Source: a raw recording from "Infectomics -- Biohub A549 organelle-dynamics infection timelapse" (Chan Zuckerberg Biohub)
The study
Live A549 human lung adenocarcinoma cells are imaged in 3D over time on Mantis, a correlative label-free and light-sheet microscope, to follow organelles with and without virus. With this marker the archive holds 45 dengue fields (five wells) and 9 uninfected control fields (one well). Fields of one well can overlap, so they are not independent replicates.

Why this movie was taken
It is one field of that collection, not chosen for what it shows. Dengue virus was given at MOI 5. Left panel, fluorescence: green is SEC61B (endoplasmic reticulum); magenta is pAL40, a viral infection reporter. From general knowledge, not the record, sensors of this kind are anchored in the endoplasmic reticulum and move into the nucleus once the viral protease cuts them. Right panel: label-free phase of the same field, one plane. There are 67 frames, 30 min apart, from 3 h to 36 h after infection (taking the archive's 'hours post perturbation' as the first frame); 0.227 µm per pixel. Fluorescence is a projection that may miss part of the cells' depth, shown with gamma 0.7; bright parts can saturate. Bleaching, drift and focus are uncorrected.

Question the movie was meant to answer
Do the reporter, the endoplasmic reticulum marker and the cells' appearance change over this period, and if so when and in which cells?

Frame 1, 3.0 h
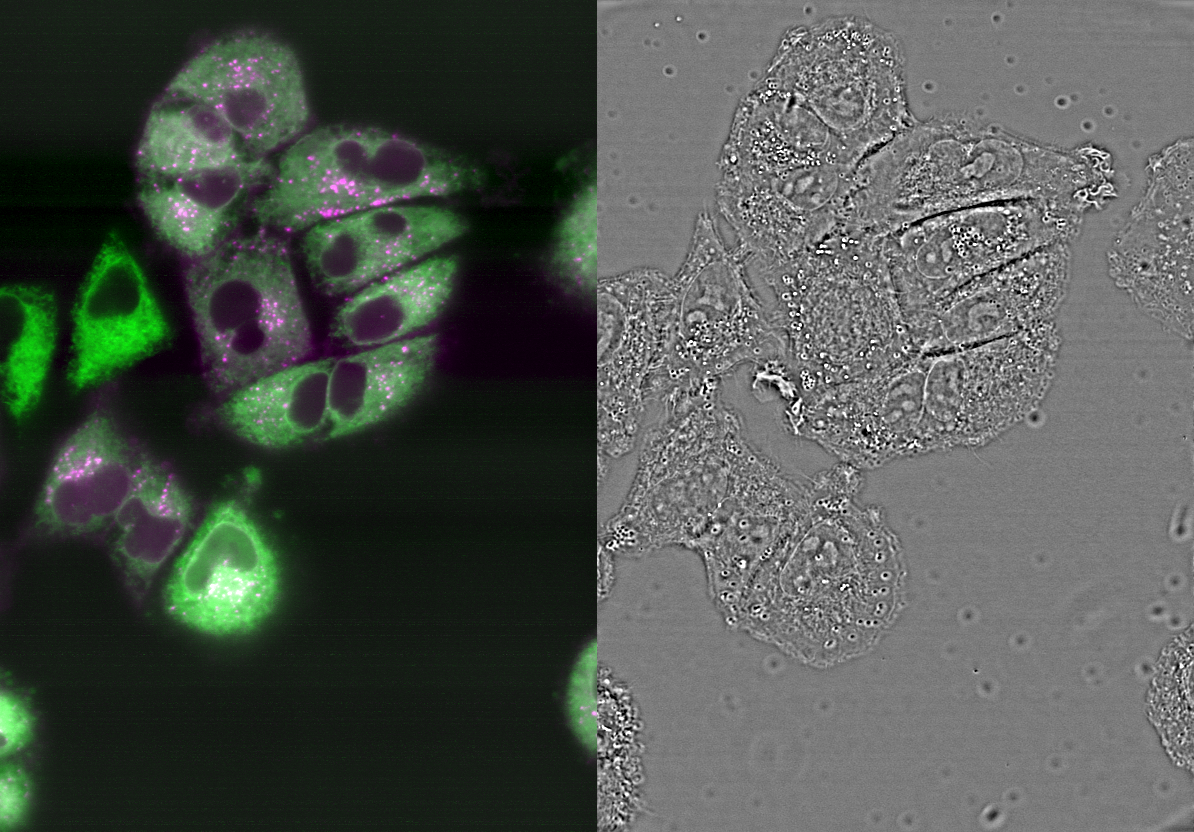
These A549 cells are lung epithelial cells whose endoplasmic reticulum (ER) is both their secretory factory and the site dengue exploits. SEC61B belongs to the Sec61 translocon, which threads new proteins into the ER, so it outlines this membrane and the continuous nuclear envelope. In other work, dengue enters by endocytosis, translates its RNA into a polyprotein at the ER, cuts it with NS2B-NS3 protease, and replicates in ER membrane invaginations. If pAL40 works like similar sensors, cleavage should send it into the nucleus, so the experiment asks which cells reach that point, when, and whether their ER reorganises.

At 3 h the cells look spread and intact, with SEC61B filling the cytoplasm and rimming the nuclei; several cells appear to have two nuclei or a lobed one. In most cells, pAL40 lies in puncta, often clustered beside the nucleus, over a weak diffuse signal. The puncta are possibly lysosomes or Golgi-related compartments. The nuclei carry only a faint haze, which may be uncut background or out-of-focus light, so I see no clear sign of protease activity. Two cells with strong SEC61B show almost no pAL40 and probably express little sensor, so they could be infected without reporting it. One bright, thicker-looking cell has signal over its nucleus, probably from overlying ER.

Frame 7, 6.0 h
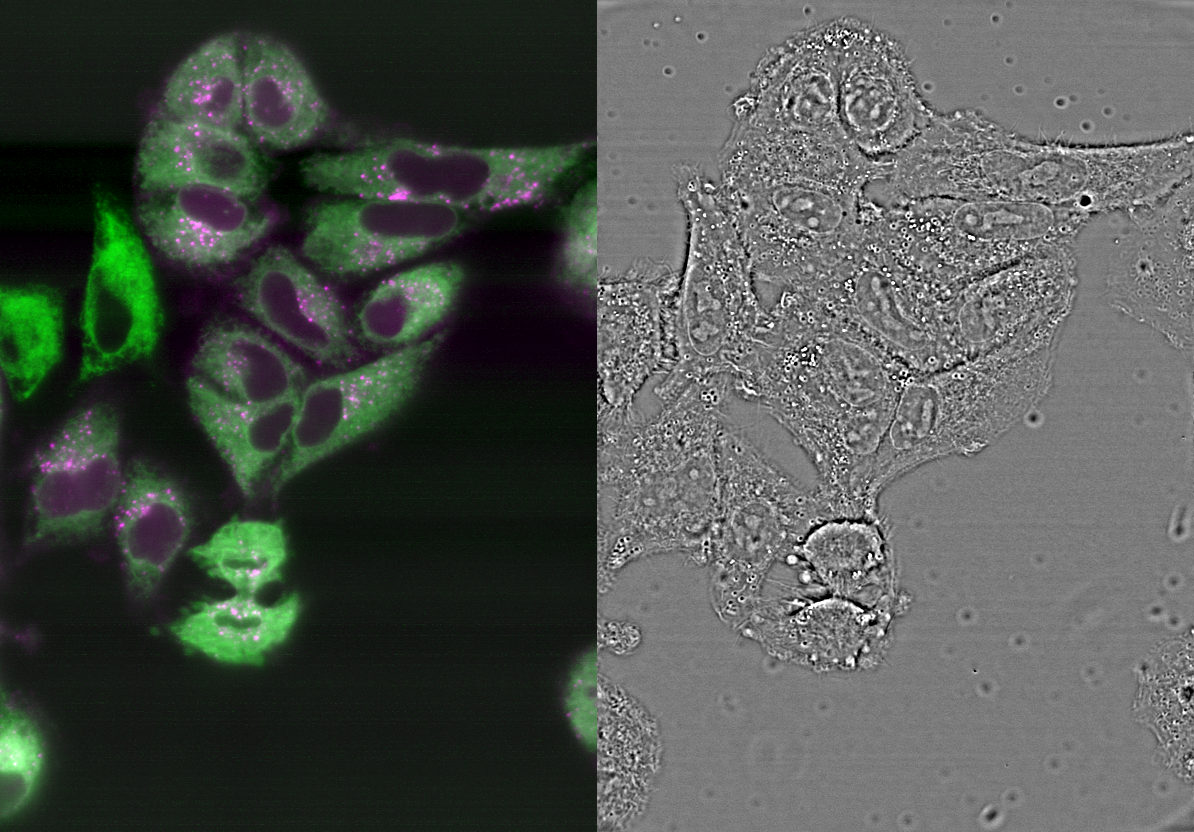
The cells are still cycling, with no sign yet of viral takeover. Three divide in turn: the low-SEC61B cell in the cluster by 3.5 h, the uppermost cell after rounding at 4.5 h, and the bright SEC61B cell, whose interphase nuclear outline is lost at 5.5 h and which is in cytokinesis at 6 h. Its ER fills both daughters but leaves slits where the separated chromosomes probably lie, with new envelope likely forming around them. pAL40 puncta gather between the first pair, then reappear in both daughters, so the carrier organelles are shared out. Completing mitosis does not rule out early infection.

Elsewhere cells migrate, and one stretches a long process toward its neighbour. I correct my nuclear count: the lowest pair in the cluster is resolving into two cells, and two seemingly double nuclei now look single and elongated.

pAL40 remains punctate, with only the same nuclear haze, so protease activity is still undetected. Mitotic envelope breakdown could itself mix soluble reporter, making newly divided cells poor evidence.

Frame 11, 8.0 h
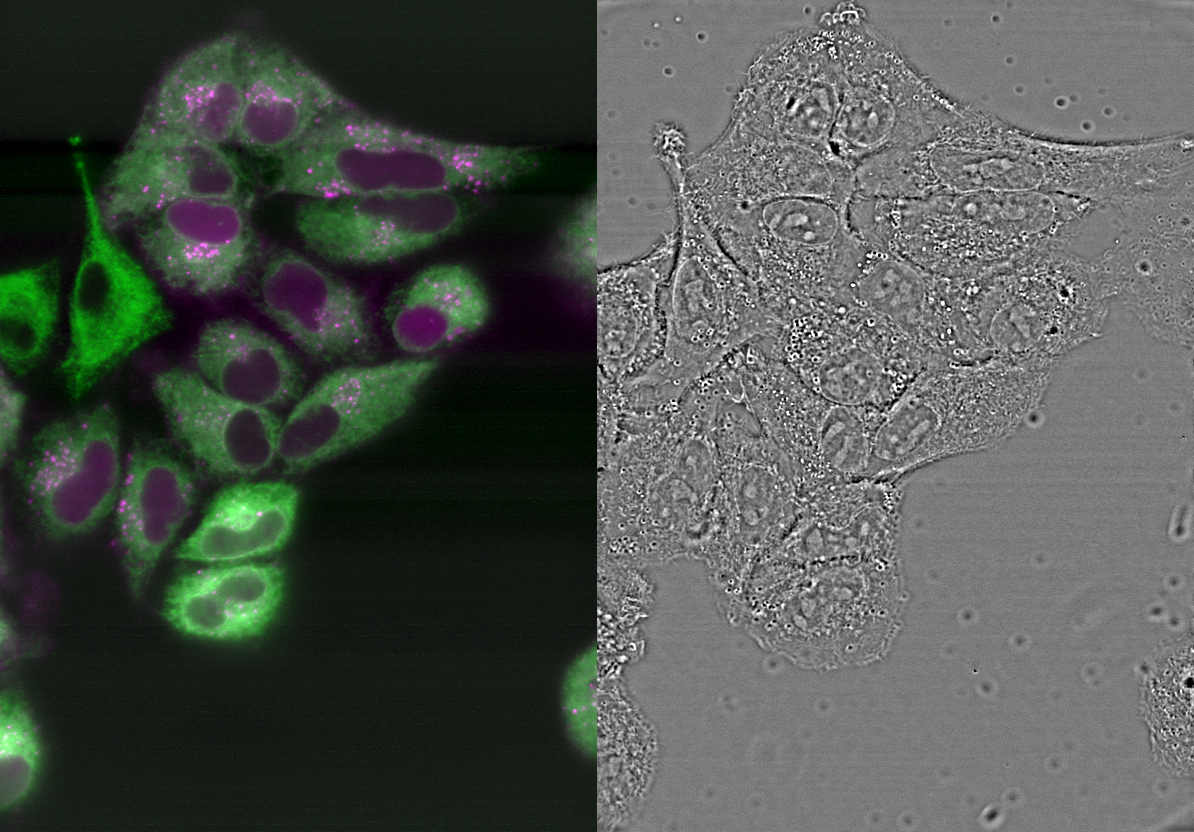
PAL40 is beginning to build up in the nuclei of a few cells, the first hint that the viral protease may be active. The clearest are the lowest cell of the upper cluster, whose nucleus brightens stepwise from about 6.5 h, and the small cell at the cluster's free edge, brightest at 8 h. The central cell and the elongated upper cell rise more weakly, while the three adjoining cells below stay dim, which argues against a uniform imaging change. Puncta persist, so they are not simply emptying into the nucleus; cleaved reporter probably comes from the diffuse pool. The edge cell also contracts at 7.5 h and its nucleus becomes smaller and rounder, so compaction could raise its signal. I call this provisional.

The dividing cell has finished: by 6.5 h SEC61B rims closed, lobed nuclei in both daughters, which spread again without clear nuclear pAL40. Mitotic mixing therefore left no obvious nuclear accumulation here. The ER elsewhere shows no distinct virus-like remodelling, and the strong-SEC61B cell that lacks reporter keeps extending and retracting a process.

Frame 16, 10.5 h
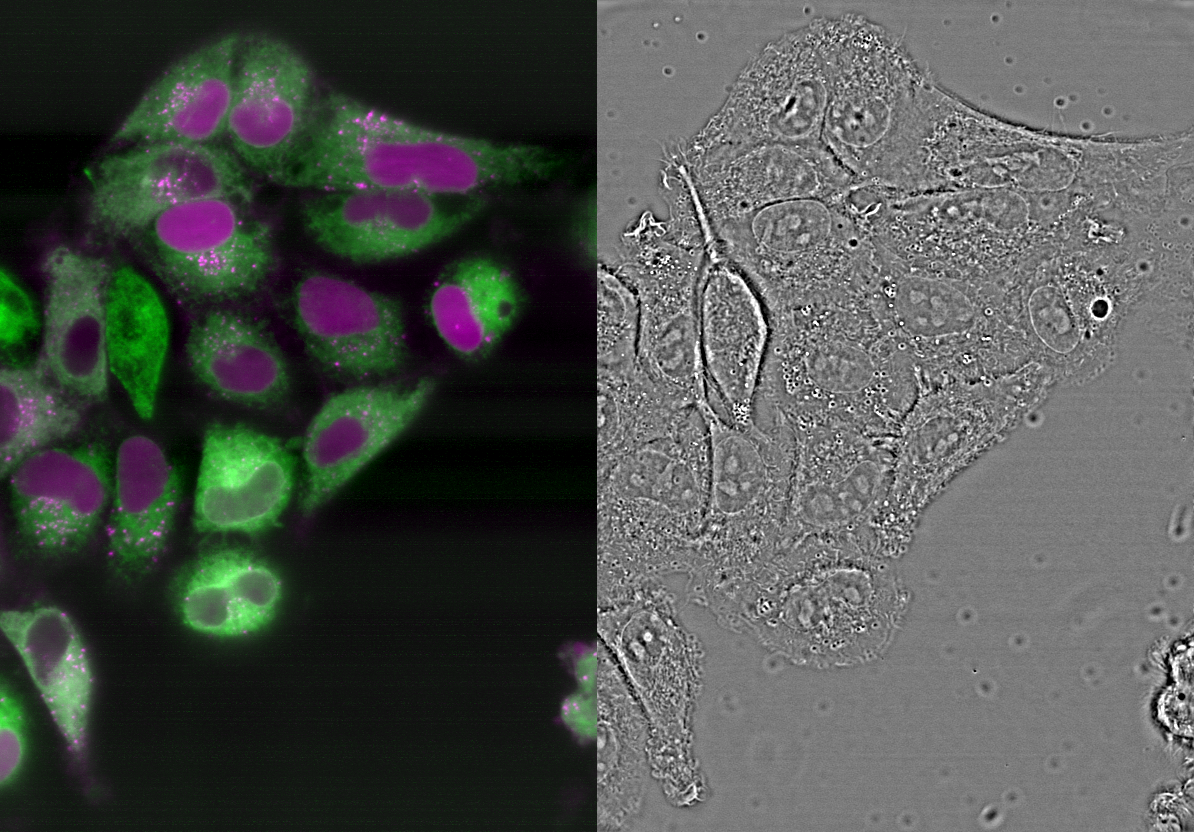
Reporter cleavage now appears to be spreading from a few cells to most reporter-bearing cells, consistent with viral protease building up at different times in each. Nuclear pAL40 climbs steadily in the edge cell, the lowest cell of the upper cluster and the elongated cell, then in the central cell, the top pair and the two cells on the lower left. Two of the three formerly dim neighbours brighten from about 9.5-10 h; the third migrates away, its nucleus still dark. Meanwhile pAL40 over the ER thins relative to SEC61B, by about a fifth since 8 h, as expected if the anchored pool is being cut. The staggering, with low signal in the strong-SEC61B daughters, argues against a general rise. In uninfected control fields of this age the nuclei stay darker than the ER around them and the ER keeps its pAL40, so slow reporter build-up is an unlikely explanation.

The edge cell's ER gathers on one side against an indented, no longer compact nucleus, so compaction alone now seems an unlikely cause of its signal. By 10.5 h a round, phase-dark body there excludes SEC61B. Such bodies have come and gone in this cell since 7.5 h and also occur in uninfected cells, so it is probably an ordinary vacuole rather than viral remodelling. The reporter-poor strong-SEC61B cell contracts into a thick spindle; infection there remains unreadable.

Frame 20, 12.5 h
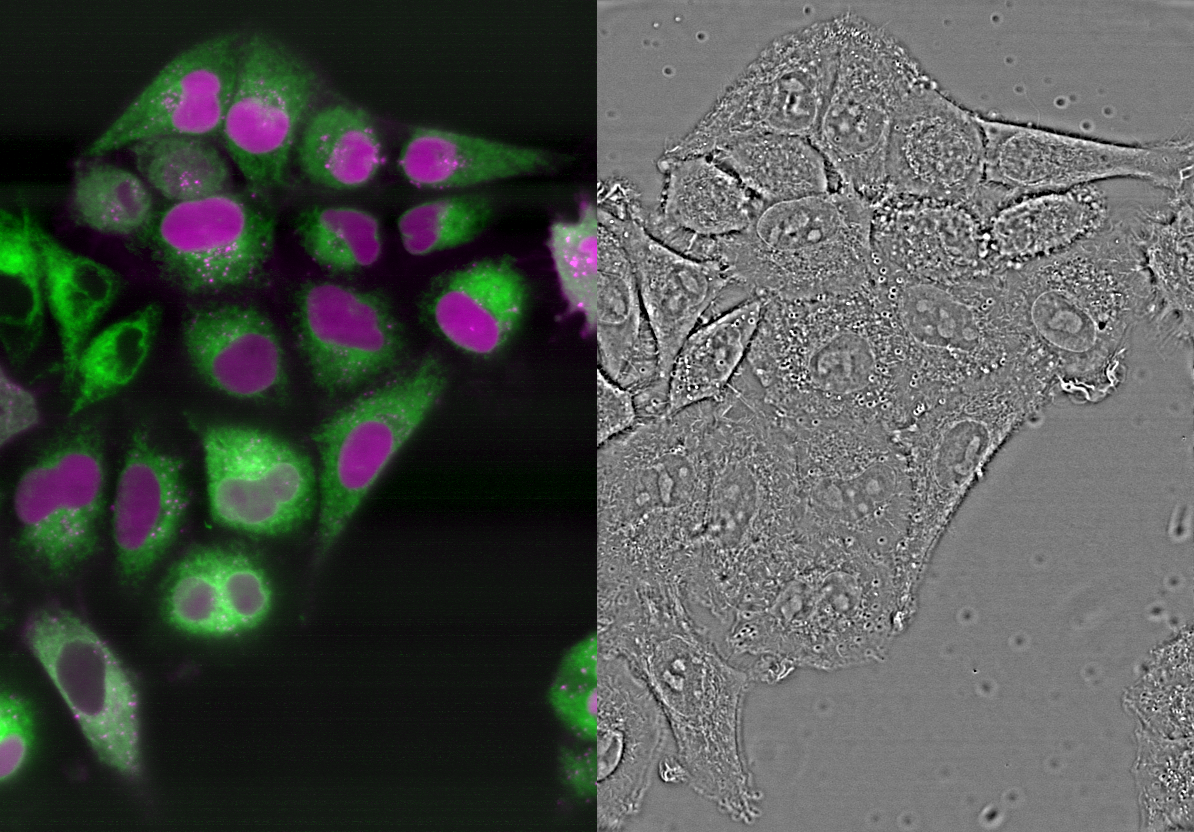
The infected culture is still dividing, and mitosis now tests what nuclear pAL40 means. The elongated upper cell rounds by 12 h, its strong nuclear signal disperses through the cell around a dark chromosome band, and by 12.5 h both daughters have bright nuclei again. The cell below it, in cytokinesis at 12 h, does the same. This fits a soluble, cleaved reporter that is released when the envelope breaks down and rapidly reimported, probably through a nuclear localisation signal, which related sensors carry (PMC9640912). The upper-left cell, whose nuclear reporter was weaker than in most neighbours, also divides. At 12.5 h its daughters are only just leaving mitosis and their nuclei are still dim, so they cannot yet show whether reporter returns.

Nuclear pAL40 also rises without division in the elongated cell at the lower free edge and in the top pair. The strong-SEC61B pair stays low.

The reporter-poor spindle was probably entering mitosis, since it is in cytokinesis at 11 h. The edge cell's vacuole-like body has nearly gone by 11.5 h, as a transient vacuole would.

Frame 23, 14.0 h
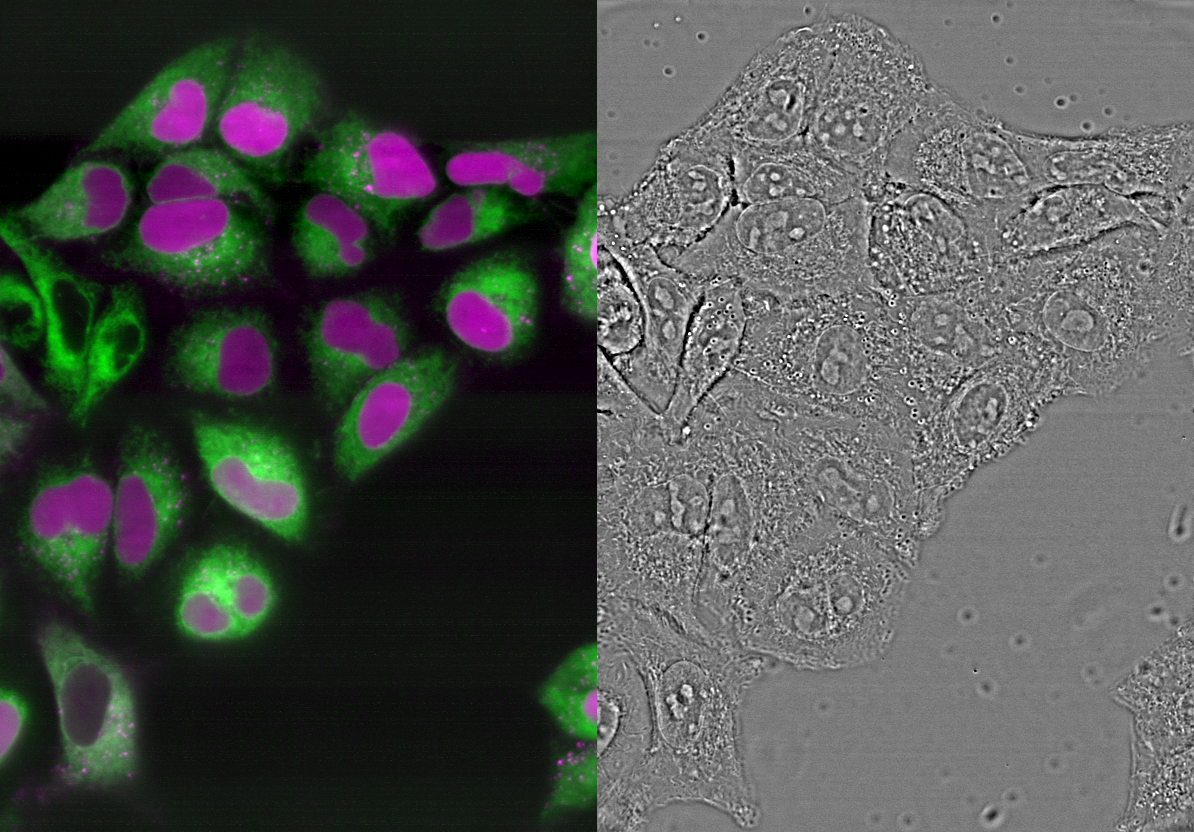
The viral protease now probably becomes detectable in some of the cells that had lagged. Nuclear pAL40 rises gradually in both strong-SEC61B daughters, clearest by 14 h, though ER above and below their nuclei still blurs the reading. The spindle-shaped cell near the bottom does the opposite: its pAL40 stays in the cytoplasm around a dark nucleus, so it makes reporter but has probably cut little of it. Such a cell argues against nuclear entry being automatic in every reporter-bearing cell.

In the upper-left daughters, pAL40 fills the nuclei from 13 h as they enlarge and respread. Import into re-formed nuclei of reporter cut before or after division fits this timing, but mitotic mixing may contribute. The other recent daughters keep bright nuclei.

The elongated cell at the lower free edge retracts its tail by 13 h, ordinary motility. SEC61B shows no distinct new ER structure, and the reporter-poor cells remain uninformative.

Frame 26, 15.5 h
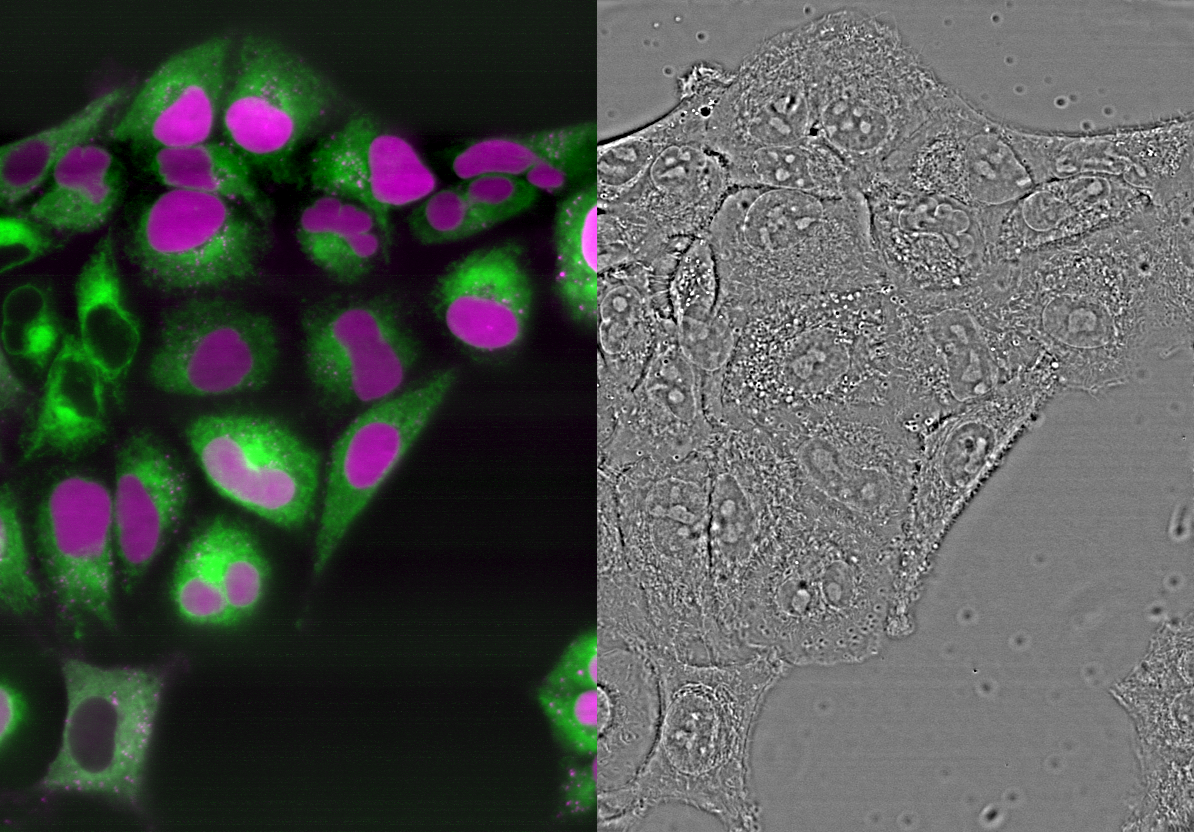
Cleaved reporter is still accumulating in nuclei, while the ER crowds more tightly beside some of them. Nuclear pAL40 rises by nearly a third in the upper strong-SEC61B daughter between 14 and 15.5 h, and more slowly across the reporter-positive cells as a group, so protease activity probably continues.

In both strong-SEC61B daughters, SEC61B tightens from about 15 h into a bright patch, in the nuclear concavity of one and against the paired lobes of the other. In other work, dengue gathers ER membranes into perinuclear replication sites. This arrangement is not new, however: the mother cell already had a juxtanuclear ER concentration at 3 h, the upper daughter had one again by about 8 h, and uninfected cells show it too. Crowding of ER around the centrosome and Golgi therefore explains it more simply than infection. A reporter-poor neighbour also forms a compact patch.

The spindle-shaped cell spreads into a polygon yet keeps its nucleus dark, so changing shape did not trigger entry.

Nuclei are pliable: one two-lobed nucleus on the lower left rounds up, while an upper-right nucleus pinches into two apparent bodies without mitosis. The free-edge cell re-extends its tail, so motility persists.

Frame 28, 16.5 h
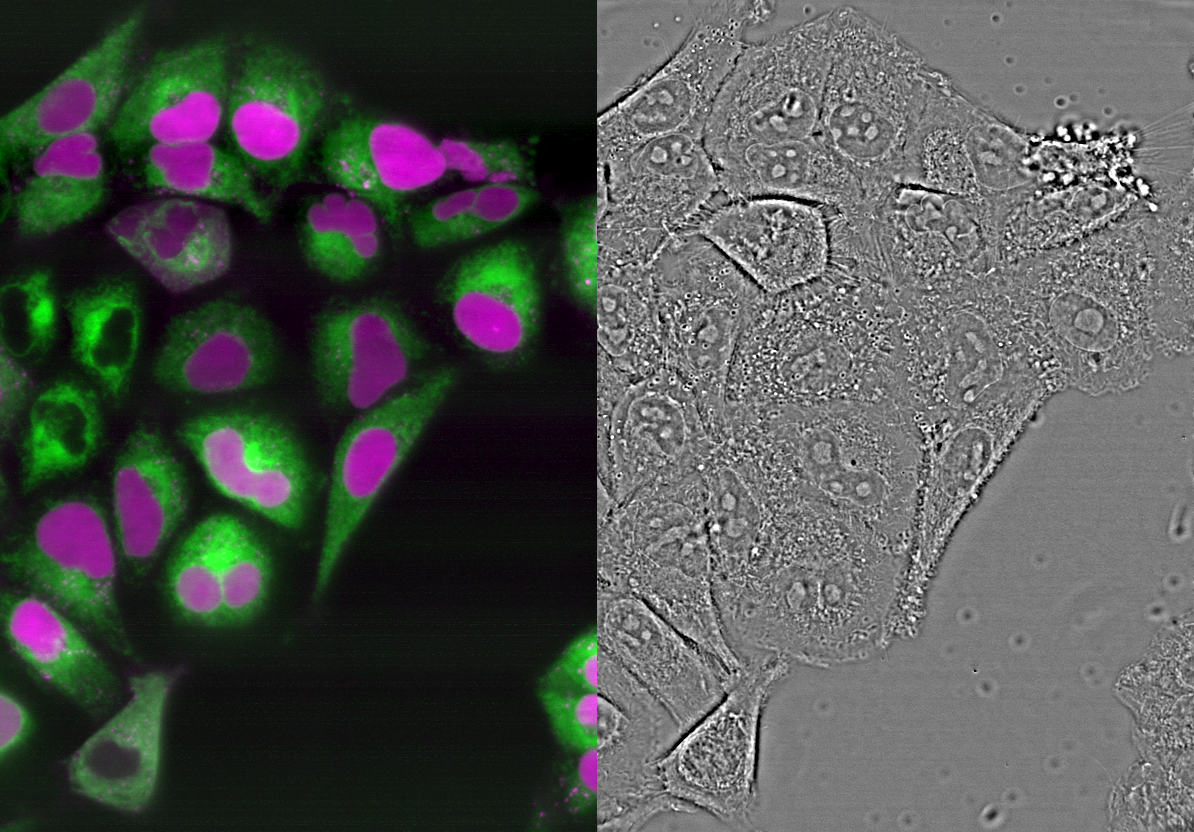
One reporter-positive cell now appears to be dying, the first likely death in this field. It is one of the upper-right cells born at the 12 h divisions, with an elongated nucleus that has carried a bud on a narrow neck since about 14 h. The cell is still flat at 16 h; by 16.5 h it has collapsed into a blebbing mass with retraction fibres, its pAL40-bright nucleus shrunken and broken up. That speed and form suggest apoptosis. The cell just below it, whose nucleus pinched into two bodies by 15.5 h, stays flat and intact, so such nuclear shapes do not by themselves announce death. Infection could be the cause, but light damage or ordinary death is possible too.

The large cell in the upper cluster contracts just as abruptly, yet probably to divide: it draws in on retraction fibres without blebbing, while nuclear pAL40 falls and spreads into its cytoplasm around an irregular, darker central region, consistent with envelope breakdown. Envelope rupture in a sick cell remains possible.

Near the bottom, the reporter-expressing cell contracts again with its nucleus still dark. The juxtanuclear SEC61B patches persist in the strong-SEC61B daughters, but reporter-poor cells keep similar ones, so the patches are not specific evidence of infection.

